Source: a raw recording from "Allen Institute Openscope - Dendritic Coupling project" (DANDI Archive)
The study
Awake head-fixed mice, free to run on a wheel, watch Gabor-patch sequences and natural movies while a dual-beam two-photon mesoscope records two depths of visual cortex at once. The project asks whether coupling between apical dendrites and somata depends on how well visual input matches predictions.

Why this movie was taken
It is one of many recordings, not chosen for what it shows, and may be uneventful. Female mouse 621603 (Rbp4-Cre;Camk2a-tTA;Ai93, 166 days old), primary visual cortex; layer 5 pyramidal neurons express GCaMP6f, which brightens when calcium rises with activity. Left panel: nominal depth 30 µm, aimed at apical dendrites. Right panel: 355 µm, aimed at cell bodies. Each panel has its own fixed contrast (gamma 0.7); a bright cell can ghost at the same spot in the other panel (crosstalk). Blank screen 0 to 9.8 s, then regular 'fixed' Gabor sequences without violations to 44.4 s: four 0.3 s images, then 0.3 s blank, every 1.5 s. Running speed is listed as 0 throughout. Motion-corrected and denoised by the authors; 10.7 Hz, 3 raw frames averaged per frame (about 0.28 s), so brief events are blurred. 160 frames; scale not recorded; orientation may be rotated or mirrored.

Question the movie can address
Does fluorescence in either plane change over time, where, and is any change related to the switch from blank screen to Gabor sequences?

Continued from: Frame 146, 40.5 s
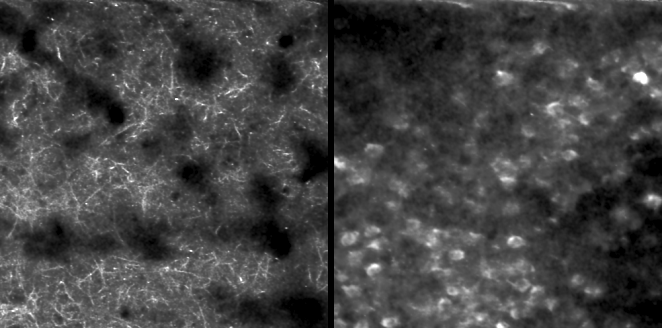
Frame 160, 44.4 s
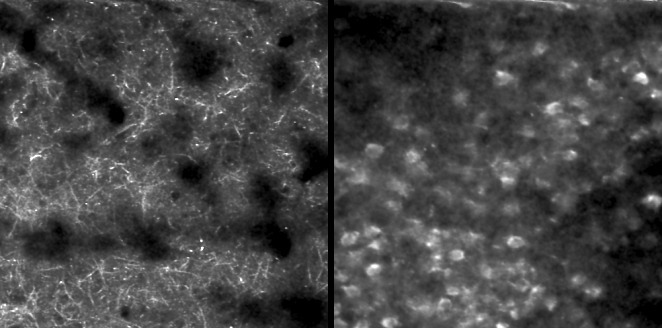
Layer 5 keeps firing through separate cells to the end of the movie, with another soma-tuft coincidence. The far upper soma fades from its 40.5 to 40.8 s burst, then brightens again, more weakly, at 42.2 and 43.9 s. At 41.1 to 41.3 s, two thick segments below the upper vessel light up together, probably one tuft filled by a dendritic or back-propagating spike, and are back near the mesh by 41.9 s. A compact profile in the dense cluster, probably the one active at 30.4 s, flares in the same period, but a link is unproven.

At 41.9 s, a soma in the upper field becomes a solid disc while a thick branch and an elongated segment light up in the tuft plane; all have subsided by 42.5 s. Back-propagating or dendritic spikes could link them, but shared input is equally possible. This falls about 0.6 s into a sequence, yet it is a single occurrence.

From 43.9 s the mid-depth soma that flared at 38.5 s climbs again, and by 44.4 s it is bright with a separate tuft segment, too soon after the last onset to be a response to it. Across the movie, the first Gabor onset came with a brief rise in several somata, but no response recurs reliably; selective visual responses remain possible.

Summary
Layer 5 pyramidal neurons gather input on basal dendrites and somata at depth and on an apical tuft near the surface. Spikes or dendritic calcium entry in either compartment raise GCaMP6f fluorescence. Here, firing stayed sparse and mostly moved between individual cells or small groups. Under the blank screen, several somata flared (3.4 to 7.3 s), several tuft segments lit up at 3.6 s and a whole curved process at 7.8 s. During Gabor sequences, six or seven somata rose together at 10.3 s, and staggered runs followed at 16.5 to 17.3 s and 21.5 to 22.9 s. Tuft branches lit up in groups at 11.5, 15.6, 22.3, 25.1 to 25.7, 26.3, 28.8 and 41.3 s. Soma and tuft were active together at 3.6, 32.4, 34.4, 37.4, 38.8 and 41.9 s, probably through back-propagating or dendritic spikes, or through shared input. Most events faded within about a second as calcium cleared, with thin branches often dimming before somata. The deep haze also rose and fell diffusely, most at 26.8 and 37.4 s, from pooled neurite activity or small focal changes. Most somata otherwise held a steady baseline.

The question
Partly. Fluorescence changes in both planes: in individual somata at depth, for example above the cluster at 16.8 s and in the dark zone at 37.4 s, and in tuft branches near the surface, as at 25.7 s. About half a second after the switch at 9.8 s, six or seven somata rose together (10.3 to 10.6 s), as an onset response would; only a few small tuft segments joined. This did not recur reliably: similar groups appeared in the fifth, ninth and nineteenth sequences, and the third and fourth evoked almost nothing. Event times in neither plane clustered at one sequence phase beyond chance, whereas in another mouse of this project they did, with a clear rise in both planes after the first onset. Events were two to three times as frequent during Gabors as during the blank in both planes, but the blank is short and was seen once, and rates can drift. Multi-branch tuft events occurred before the switch too. Selective or adapting responses remain possible; averaging could hide brief ones.

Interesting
1. One dark-zone soma fired at 34.4, 37.4 and 38.8 s. The same tuft branches were silent, strong and then weaker, following the size of the somatic rise. They may belong to one neuron whose larger bursts reach the tuft, in line with the loss of small somatic events on the way to V1 layer 5 tufts (PMC6974354). Confidence is low to moderate. Tracing the trunk in a z-stack with sparse labelling, then correlating both compartments over the full session, would test this.

2. The thick tapering branch and its neighbour fired together three times, at 11.5, 25.4 to 25.7 and 28.8 s, longest the second time and at different sequence phases. They may share a parent dendrite that generates both prolonged and brief calcium events. Confidence is fairly high for co-activation, low for mechanism. Faster imaging and tracing, with calcium-channel or NMDA-receptor block, could separate the causes.

3. A soma at the cluster's upper margin and one in the upper field were active together near 10.3, 17.0 and 22.3 s, at different sequence phases. They may share input that is not visual. Confidence is moderate. Correlating them over the full blank and Gabor periods would test this.

4. Some somata nearly invisible at rest flared strongly, such as those at 27.4 and 34.4 s. Sparse "dark" areas may hold quiet labelled cells that brightness-based detection misses. Confidence is fairly high for the flares, moderate for the cause. Activity-based segmentation, plus a structural red marker, would test this.

